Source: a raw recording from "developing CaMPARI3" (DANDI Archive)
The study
CaMPARI is a fluorescent calcium sensor that violet light converts permanently from green to red while calcium is high. Its fluorescence also dims reversibly on binding calcium, the opposite sign to GCaMP. To develop CaMPARI3, the authors expressed CaMPARI1 and candidate variants in mice with viral vectors and compared them by two-photon imaging of the living visual cortex.

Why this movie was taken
It is one of many recordings made for that comparison. It shows variant 17, delivered by retro-orbital injection of a PHP.N-capsid virus, 120 µm deep by the recording's name, with 950 nm excitation, during visual stimulation (type and timing not stored). Left: fluorescence; active neurons get darker. Right: same area, dimming below each pixel's 85th percentile in this clip, in noise units, shown as white. The clip covers 0 to 59.6 s, 150 frames 0.4 s apart, each averaging 12 raw frames (the first 1800 of 9640), smoothed in time and space. It is a 172 x 172 px crop of a 512 x 512 field, placed using the authors' traces, so not a random sample. Scale not recorded. Motion and bleaching are uncorrected; faint flickering mottle is noise, and movement, bleaching, stray light or vessel shadows can also show on the right.

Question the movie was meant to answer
Does the fluorescence of cells expressing this variant change during the recording, and if so where, when and in which direction?

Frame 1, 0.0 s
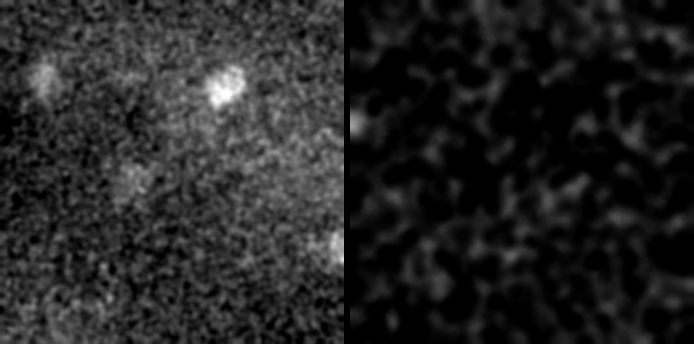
These are cells in the upper cortical layers of a living mouse's visual cortex, probably layer 2/3 neurons given the 120 µm depth, making CaMPARI variant 17 from a virus that reached the brain through the blood. When a neuron fires, voltage-gated channels admit calcium. In CaMPARI, calcium-bound calmodulin grips a peptide fused to the fluorescent protein, and this change dims the green form until calcium is pumped out again. Spiking should therefore show as a soma darkening and then recovering over roughly seconds. Permanent conversion would need violet light, and none is described here, so the clip tests only the reversible dimming while the animal receives visual stimuli.

Expression looks uneven: one soma is strongly bright, a second is cut off by the field's margin, and two are fainter. Of these two, the one level with the brightest cell stands above the surrounding glow by roughly half as much as that cell does, and the lower one by about a third. The glow probably comes from fine dendrites and axons. Unequal virus uptake could explain the differences, but so could focal depth or resting calcium, since a bright cell may simply be a quiet one. None of the visible somata is matched by clear dimming now. The one compact dimmed patch lies at the field's margin near a fainter soma, with no distinct cell body under it, so whether it is an active cell or process, or movement, remains open.

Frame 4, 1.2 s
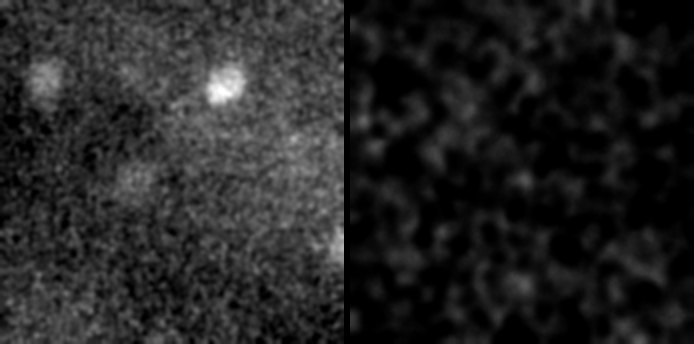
The labelled neurons appear to stay near their resting calcium level: the brightest soma, the two fainter ones and the one cut by the margin all hold their fluorescence, and none has a soma-shaped patch of dimming over it. With little calcium-bound calmodulin, most of the sensor should remain in its bright form. Sparse firing is common in layer 2/3, so a second of silence is unsurprising, although one or two spikes could dim the sensor too little to rise above this noise.

The dimmed patch at the margin fades within about 0.8 s and leaves only mottle. Calcium clearance in a small process could do that, but so could brief tissue movement or noise, which is stronger in the clip's first frames, so its case as neural activity is now weaker. A faint streak beside the brightest soma may be a proximal dendrite, but it is barely above the surrounding glow.

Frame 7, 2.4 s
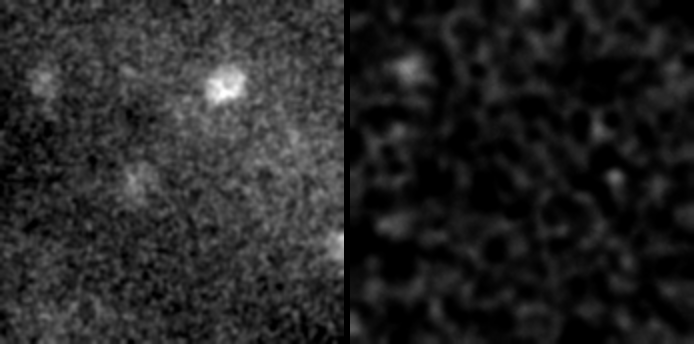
The fainter soma on the far side of the brightest cell may be starting a calcium rise. It holds its fluorescence to about 1.2 s, is already losing brightness by 1.6 s, and by 2.4 s its contrast with the surrounding glow has fallen by about a third, while a compact dimmed patch builds over its flank across the same frames. If the cell has fired, calcium entering through voltage-gated channels would be loading calmodulin and shifting CaMPARI into its dim form, and dimming that grows steadily for about a second would suit a burst of spikes.

The patch, however, sits off-centre on the soma, as it would if the cell slid slightly sideways or out of focus. The brightest soma stays in place and bright, which argues against a large shift of the whole field, but the other faint soma looks slightly sharper, so a small focal change remains possible. Recovery over the next seconds with the cell in the same place would favour calcium.

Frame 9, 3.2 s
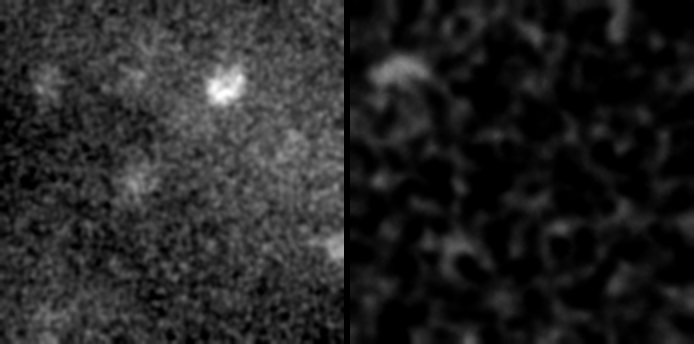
The fainter soma on the far side of the brightest cell is probably still in a calcium rise, because the dimming there has lasted and spread rather than fading. The patch strengthens by 2.8 s, then broadens by 3.2 s into an arc across one side of the soma while the cell itself looks paler, having lost a little under half of its opening contrast. If it is firing, continued calcium entry would be outpacing the pumps that clear it, so more of the sensor there would be in its calcium-bound, dim form. The dimming has grown without a break for well over a second, and averaged over the soma it now exceeds the fluctuations of cell-free tissue, which makes noise alone unlikely.

The arc is wider than the visible soma and leaves its opposite side less affected. It could include cytoplasm or a dendrite too faint to see, but a crescent is also what a small shift would leave. The brightest soma changes slightly in outline, so some motion is possible, yet neither it nor the other soma develops a matching crescent, which favours a local cause. No recovery is visible yet.

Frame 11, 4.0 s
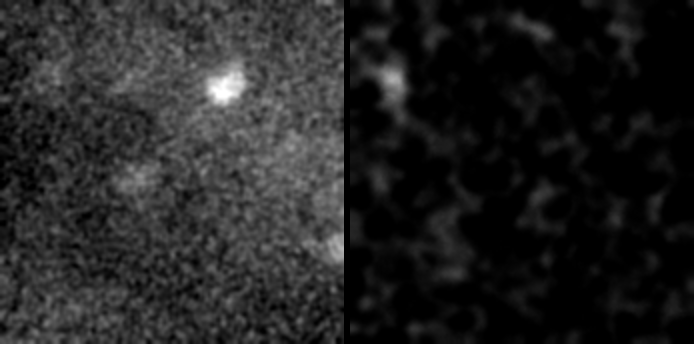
The fainter soma on the far side of the brightest cell is probably still in a high-calcium state, and the dimming now fits its cell body better than before. The arc of 3.2 s loses its far end by 3.6 s, and by 4.0 s it has become a stronger, compact patch over the soma's own position, where the cell has almost sunk into the surrounding glow. If this cell has been firing, calcium entry is still matching or outpacing clearance, keeping much of its CaMPARI in the calcium-bound, dim form. This weakens the earlier worry that the patch was only a crescent left by sideways slip.

Movement is not excluded. The patch changed shape as it settled, and the brightest soma and the other faint soma also change outline slightly, so a small focal shift could help hide a weakly labelled cell. Neither of those somata dims comparably, however. A faint tail below the patch could be a dendrite, but is close to the mottle. Recovery has not begun.

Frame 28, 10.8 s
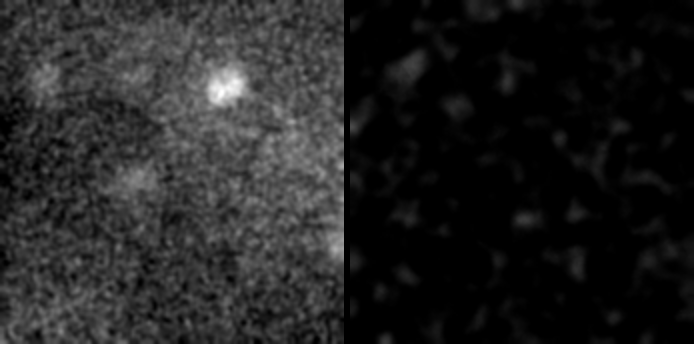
The fainter soma on the far side of the brightest cell has probably gone through a calcium transient and is about halfway back. Its dimming steadies around 4.4 to 5.6 s, deepens again to a maximum near 6.4 s, when the cell is lost in the surrounding glow, and is still strong at 8.4 s. The soma then brightens steadily and by 10.8 s is visible in its original place, having regained just over half of the contrast it lost. This recovery favours calcium: as firing stops, pumps and exchangers clear the ion, calmodulin releases it, and the sensor returns to its bright form.

The stepped build-up and several seconds of strong dimming suggest sustained or repeated spiking rather than one brief burst. Half of the recovery takes about 3 s, close to the roughly 2.4 s half-time implied by CaMPARI1's calcium release in vitro (PMC6202339), so the sensor itself may set much of that pace. With no stimulus timing, a visual response cannot be claimed.

The brightest soma looks slightly hollow around 6.4 to 7.2 s, so a small focal shift may contribute. Yet it scarcely moves sideways or dims, and the other faint soma dips only slightly, making movement a weaker explanation. The soma cut by the margin also pales for about a second near 5.6 s; too little of it is in view to tell activity from movement.

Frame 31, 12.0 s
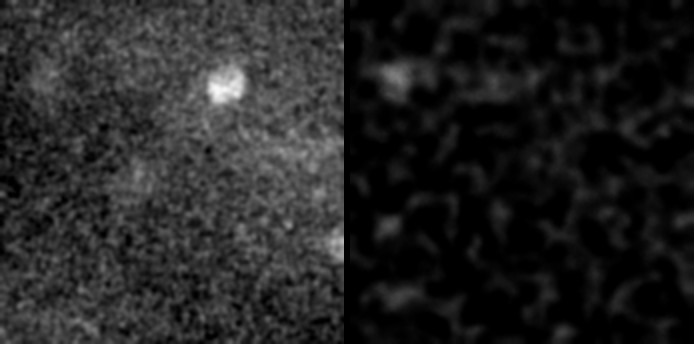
The fainter soma on the far side of the brightest cell may be starting a second calcium rise before fully clearing the first. A weak dimmed patch still lay on its flank at 10.8 s. That patch strengthens and moves onto the soma by 11.6 s, and by 12.0 s the cell has faded again. If this is renewed spiking, fresh calcium is reloading calmodulin before all the sensor has returned to its bright form. The dimming is still modest, and about a second of steady loss cannot yet separate it from a fluctuation.

Movement is a stronger rival this time. The other faint soma also looks paler, the brightest soma becomes more compact and notched, and a diffuse band between the brightest cell and the dimming one darkens weakly, including a faint spot lying between them. A small focal shift could do all this, although shared neuropil activity might add to the band. Dimming that deepens on this soma alone would favour calcium.

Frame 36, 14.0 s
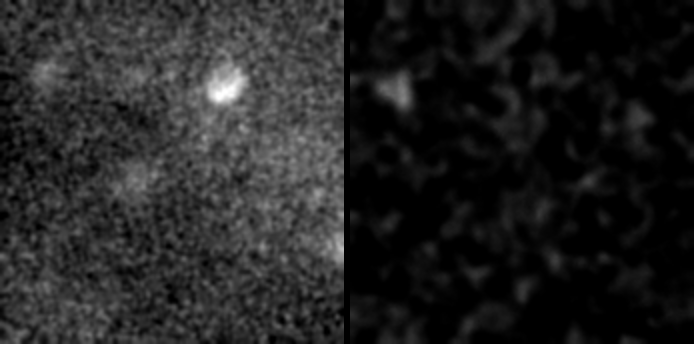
The fainter soma on the far side of the brightest cell probably did have a second, smaller calcium rise. Its dimming strengthens to about 12.8 s, then weakens slowly, and the cell is only beginning to stand out from the surrounding glow at 13.6 to 14.0 s. The darkened band toward the brightest cell has largely faded by 13.2 s, and the other faint soma looks clear again while this one is still dim, so the focal shift I suspected at 12.0 s now explains less. If it is calcium, a short burst probably reloaded some calmodulin, and clearance began to win within about a second.

Recovery is incomplete and uneven. At 14.0 s the soma still has less than half of its opening contrast, and a compact dimmed patch remains along one flank, which could be calcium-bound sensor in cytoplasm or a proximal dendrite, or a slight sideways slip. The brightest soma also becomes lopsided, so some movement is likely, though it shows no comparable dimming.

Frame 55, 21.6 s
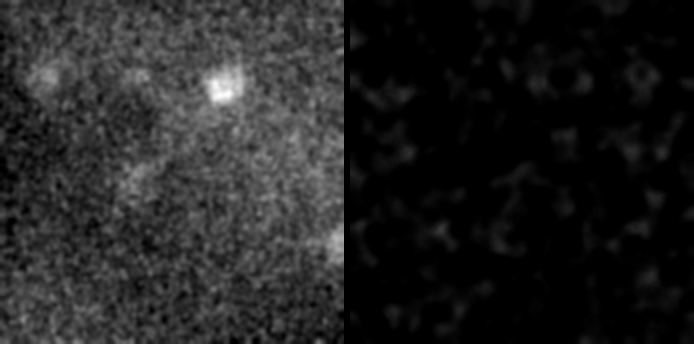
The fainter soma on the far side of the brightest cell probably clears more of its calcium, but slowly and with an interruption. Its dimming weakens to about 15.2 s, then deepens briefly again to 16.8 s, nearly to the contrast it had at the second low, before falling sharply by 18.4 s. A few more spikes could have reloaded the sensor. The other faint soma pales at about 16 s too, however, without a compact dimmed patch, so focus or noise could contribute.

A weak dimming returns at 19.2 to 20.0 s and fades, and by 21.6 s what remains is hardly above the mottle, with the cell visible in its original place. It has regained only about two-thirds of its opening contrast. Calcium still above its starting level, sensor slow to release it, or a slow focal drift could each leave that shortfall. The mottle across the whole field weakens from 17.6 s, but that field-wide brightening is much smaller than the soma's own gain, so most of the recovery is local. The brightest soma shows no sustained dimming.

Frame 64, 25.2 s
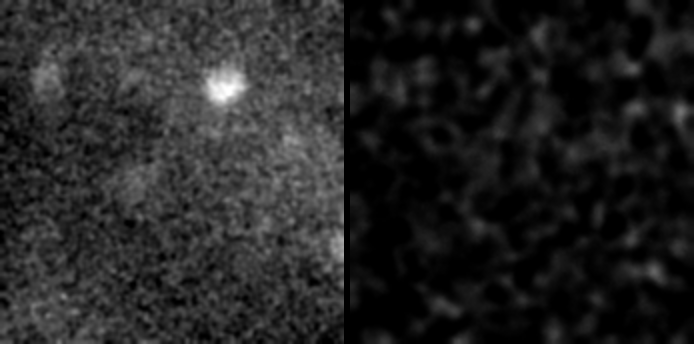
The labelled neurons show no clear new calcium transient over these 3.6 s. The soma that dimmed twice remains visible without a compact dimmed patch building over it, so there is no sign of another rise as strong as the first two. It still stands at roughly two-thirds of its opening contrast. If it has stopped firing, its pumps have returned much of its CaMPARI to the bright form, though either a little residual calcium or a small change in focus could keep it below its start. The brightest soma stays bright.

Mottle returns across the whole field and strengthens by 25.2 s, including where there are no cells, so motion, light level or noise explains it better than shared calcium entry. A faint elongated band beside the brightest soma around 24.0 s becomes patchy afterwards. Shared activity in fine dendrites and axons or a vessel shadow could produce it, but it is barely above the mottle. The soma cut by the margin looks paler by 25.2 s, with dimming over it no clearer than the mottle, so a slight shift of the tissue explains that at least as well as calcium.

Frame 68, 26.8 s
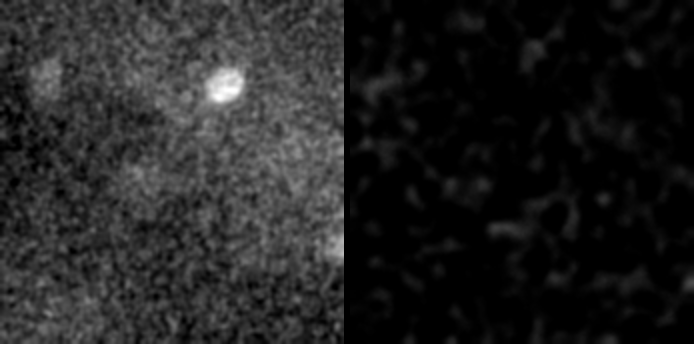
The labelled neurons probably remain near resting calcium, with no new transient in these 1.6 s. The soma that dimmed twice and the other faint soma both stay visible, and the weak flecks near them are no stronger than the mottle. Calcium extrusion is presumably keeping most of their CaMPARI unbound and bright.

The mottle fades across the whole field from 26.0 s, including where no cell is visible, so a field-wide drift in light level or focus explains it better than simultaneous calcium clearance in many cells. The soma cut by the margin stands out again, without a dimmed patch having formed over it, which supports tissue shift for its earlier paleness. The brightest soma stays bright but becomes more compact, with a slightly darker interior by 26.8 s; a small focal change toward its sensor-poor nucleus could do this. A faint broken ring in the neuropil matches no visible soma and is probably noise.

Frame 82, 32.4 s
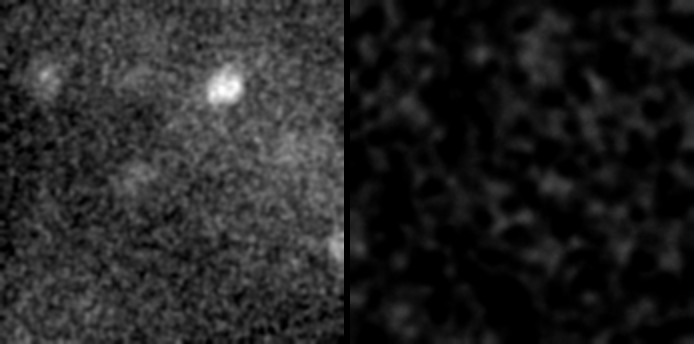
The labelled neurons show no clear new calcium transient for these 5.6 s. The soma that dimmed twice remains visible in its original place, at about 70% of its opening contrast, and no compact patch builds over it, so extrusion is presumably keeping most of its CaMPARI unbound and bright. That it has held this brightness for about 10 s supports reversible dimming in the earlier episodes, rather than bleaching, which would not have recovered.

The soma cut by the margin loses about two-fifths of its contrast for roughly a second around 28.8 s, under weak dimming, and returns by 30.0 s. A brief calcium rise would fit, but so little of the cell is in view that a small focal shift is as likely. At the same moment a compact patch appears in the neuropil above the brightest soma, with no visible cell beneath it. The other faint soma changes no more than the noise.

Weak dimming spreads through the neuropil from 30.4 s and is strongest by 32.4 s. Shared activity in dendrites and axons, perhaps driven by arousal or a stimulus, could do this. Its patches follow no cell and keep changing place, however, and similar mottle has come and gone before, so drift in light or focus is likelier.

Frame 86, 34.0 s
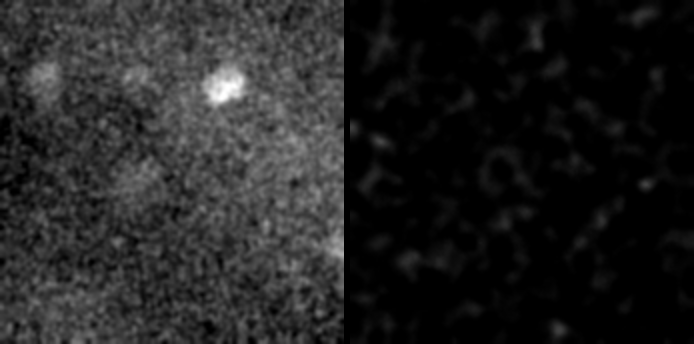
The labelled neurons probably stay without a strong calcium transient. The brightest soma holds its fluorescence, and both faint somata stay detectable, although the one below the brightest cell's level becomes more diffuse by 34.0 s. A very weak ring overlaps its flank, as calcium in cytoplasm around a nucleus might, but it is off-centre and appears in only one frame, so noise or a slight focal shift is likelier. The faint soma level with the brightest cell dips slightly at 32.8–33.2 s, just as the whole field is dimmest, and is back by 34.0 s, so this is weak evidence of spiking.

The neuropil dimming persists to 32.8 s, then falls sharply across the field by 33.6 s. It fades where no cell is visible too, supporting drift in light or focus over shared activity in dendrites and axons. A compact patch in the neuropil near the brightest soma peaks at 32.8–33.2 s, in the same place as the one at 28.8 s. Recurrence there would suit a small active process or a vessel, but no structure is visible beneath it. The faint spot between the brightest cell and the fainter one, perhaps a small or out-of-focus soma and just visible earlier, stands out more during this brightening, so that need not mean calcium clearance.

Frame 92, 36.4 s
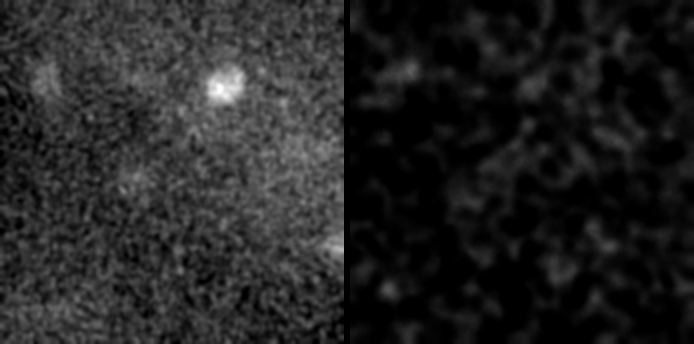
The labelled neurons probably stay near resting calcium, with no transient as clear as the first two. From 36.0 s weak dimming returns across much of the neuropil and strengthens by 36.4 s. Shared activity in dendrites and axons could cause it, but it follows no cell, while the brightest soma becomes rounder and the lower faint soma shrinks and pales. Drift in focus or light therefore remains likelier, as in earlier cycles of this mottle.

Two local changes deserve caution. The soma cut by the margin is paler at 34.4–35.2 s with a small dimmed patch at its edge, then stands out again by 36.0 s. A brief calcium rise would do this, but so would the soma slipping partly out of view. A small patch also grows beside the faint soma roughly level with the brightest cell, from 36.0 s. It is off-centre, the soma is still visible, and the whole field is dimming too, so it needs to last and settle over the cell before suggesting spiking.

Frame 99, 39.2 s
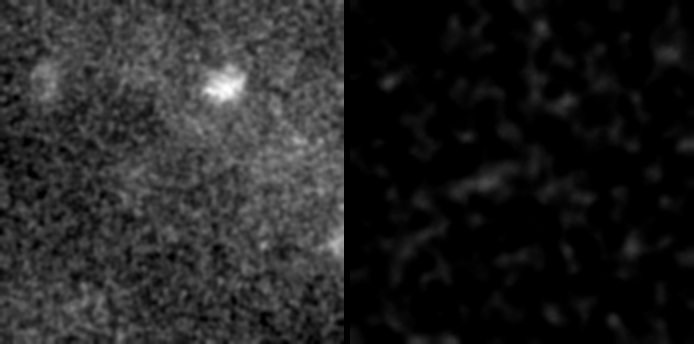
The faint soma level with the brightest cell may have had a brief, small calcium rise. The patch beside it at 36.4 s settles over the cell by 36.8–37.2 s, meeting the test I set, and the soma looks thinner and paler to 38.0 s, losing about a quarter of its recent contrast. The patch weakens after 38.0 s, and the cell is clear again by 39.2 s. A few spikes could load some calmodulin, with clearance restoring the bright form within about 2 s. However, an equally strong patch forms in the neuropil at 37.2–37.6 s with no soma beneath it, and the field as a whole is at a low then. The brightest soma also narrows and loses nearly a tenth of its contrast for under a second around 36.8 s. A small focal shift is therefore a serious rival.

The lower faint soma is distinct at 38.4 s, then sinks into the surrounding glow by 39.2 s as a weak, elongated dimmed patch appears over it while the rest of the field brightens. That contrast favours a local cause, perhaps calcium entry, but it has only just begun.

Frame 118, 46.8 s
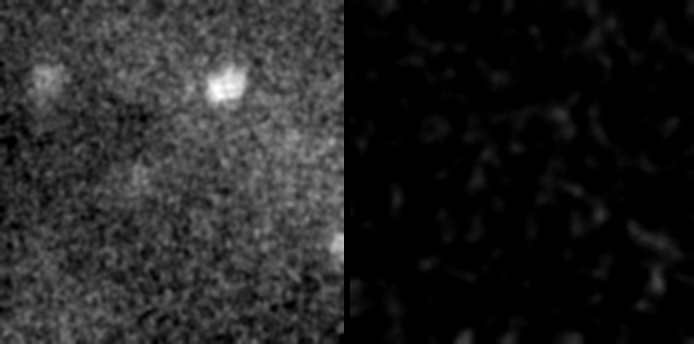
The lower faint soma probably goes through a small local dimming and recovers, and calcium is one possible cause. The dimming deepens to 39.6 s, when a compact patch sits on the cell and it has lost roughly two-fifths of its contrast, then shrinks by 40.4 s and is almost gone by 41.6 s, when the cell stands out again in its original place. Because the field around it was brightening, a change in light level does not explain it. The cell's centre dims more than its rim, however, as it might if the focal plane slipped toward a sensor-poor nucleus. The faint soma level with the brightest cell pales at 40.4 s under a weak compact patch, then clears by 41.6 s. A few spikes could do this, so I treat it as a possible brief event only.

The level soma then reaches about 90% of its opening contrast near 42.4 s, the brightest it has been since its first dimming. Calcium clearance would fit, but dimming vanishes across the whole field at 41.6–43.2 s too, so focus may help. Mottle returns by 45.6 s, when both faint somata are paler again, and the nearest patch lies beside the lower one, giving little evidence of new spiking. The brightest soma shows no sustained dimming, consistent with a quiet cell.

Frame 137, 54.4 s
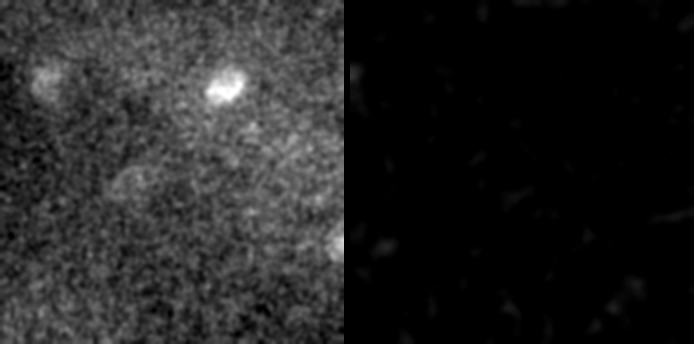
The labelled neurons probably have no strong calcium transient for these 7.6 s, with no cell repeating the sustained dimming of the first two episodes. Both faint somata remain detectable. The one level with the brightest cell pales at 48.0 s, but weak dimming covers nearly the whole field then, including places without cells, so drift in light or focus explains it better than a calcium rise. By 49.2 s most of that dimming has gone. A small patch persists in the neuropil toward the soma cut by the margin, but it has no cell beneath it and is gone by 50.4 s.

The brightest soma narrows and loses about a tenth of its contrast for roughly a second near 51.6 s, then returns. A few spikes could do this, yet the change in outline makes a small focal shift likelier. By 54.4 s the lower faint soma looks broader and slightly ring-like in a single frame, with almost no dimming over it; in so faint a cell that is probably noise rather than a view of its nucleus. The field also brightens toward 54 s, so the clearer look of the cells then need not mean calcium clearance.

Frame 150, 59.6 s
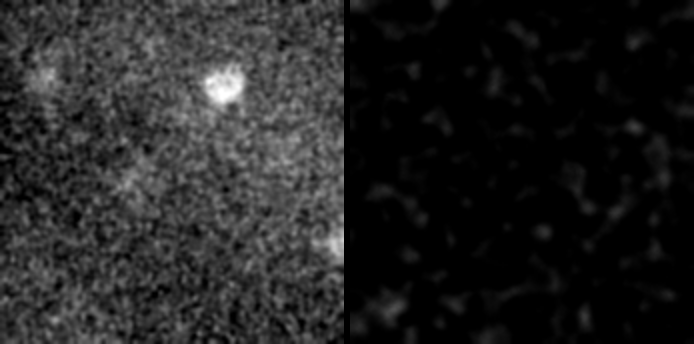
The labelled neurons probably end the clip near resting calcium, with no new transient like the first two. Both faint somata remain detectable, and the one level with the brightest cell stands at about 85% of its opening contrast for most of this interval. It pales at 58.8–59.6 s, but no compact dimmed patch forms over it. Mottle returns across the field by 59.6 s, including where there are no cells, and the last frame is grainier, so noise or focal drift is likelier than calcium entry. The brightest soma becomes rounder but stays bright, as a quiet cell would.

Over the whole minute, the strongest case for activity is one faint soma that darkened from about 1.6 s, partly recovered, darkened again more weakly near 12.8 s and, less certainly, near 16.8 s, then returned slowly. This fits calcium reversibly dimming variant 17, probably during spiking. The later, smaller events remain uncertain, and without stimulus timing none can be called a visual response.

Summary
Neurons in visual cortex express CaMPARI variant 17. Spiking admits calcium, calcium-bound calmodulin grips its peptide and the green form dims. Extrusion of calcium should then restore brightness. One faint soma, level with the brightest cell and on its far side, is clearly visible at 0 s. It begins to darken by about 1.6 s, has almost sunk into the surrounding glow by 4.0 s, and is dimmest near 6.4 s, when it has lost about 85% of its contrast with that glow. By 10.8 s it has regained just over half of the loss. Before clearing fully, it dims again more weakly, lowest near 12.8 s, with a brief further dip at 16.8 s. It then stays at roughly two-thirds of its opening contrast to about 36 s and comes within 10–15% of it only near 42 s and in the last seconds. The same soma may dim briefly around 36.8–38.4 s. The lower faint soma has a possible small event, deepest at 39.6 s. The brightest soma never shows sustained dimming, only brief dips of about a tenth. Weak dimming also comes and goes across the whole field, including where no cell is visible, so drift in light or focus probably distorts the smaller events.

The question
The movie answers this partly. Yes, one cell's fluorescence changes: the faint soma level with the brightest cell darkens, then recovers. The frames at 0.0, 4.0 and 42.4 s show it before, during and after, and those at 6.4 and 10.8 s show the peak and partial first recovery. A weaker second dimming is deepest near 12.8 s. Both exceed any fluctuation in cell-free tissue of the same size. The direction matches CaMPARI's loss of brightness on binding calcium, and recovery in place argues against bleaching. The brightest soma keeps its brightness and moves sideways by less than a twentieth of its diameter, which makes lateral movement an unlikely cause; a local change of focus is not fully excluded. Later events, including the one around 37 s, stay near the noise. The soma cut by the margin pales briefly near 5.6, 28.8 and 34.8 s, but too little of it is in view to interpret. No stimulus timing is stored, so no visual response can be claimed.

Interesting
The first dimming lasts about 8 s and builds in steps over about 4 s, then recovers by half in about 3 s. CaMPARI1 releases calcium in vitro with a half-time near 2.4 s (PMC6202339), so the sensor could set the pace of recovery, while the long build-up suggests sustained or repeated spiking. Variant 17's own release rate is not given here. I am fairly confident of the duration, but not of the cause. Recording spikes from a labelled cell while imaging it would separate the two.

The same soma dims at least twice, and perhaps two more times, then stays below its opening level for tens of seconds. It could be unusually active or stimulus-selective, with calcium slow to return, or its weak labelling could make small losses easier to detect. The slow shortfall may be partly focal drift, because the lower faint soma also ends about a fifth below its start. I am moderately sure of two events and unsure of the others. Repeated timed stimuli, with motion-corrected traces scaled to each cell's baseline, would test this.

The brightest soma stays bright throughout. It may be quiet, with little calcium-bound sensor, or simply express more. It may also be unhealthy or hold sensor that responds poorly. Its steadiness is clear, but the reason is a guess. Driving it optogenetically, or co-expressing a spectrally separate calcium sensor, would show whether its CaMPARI can dim.

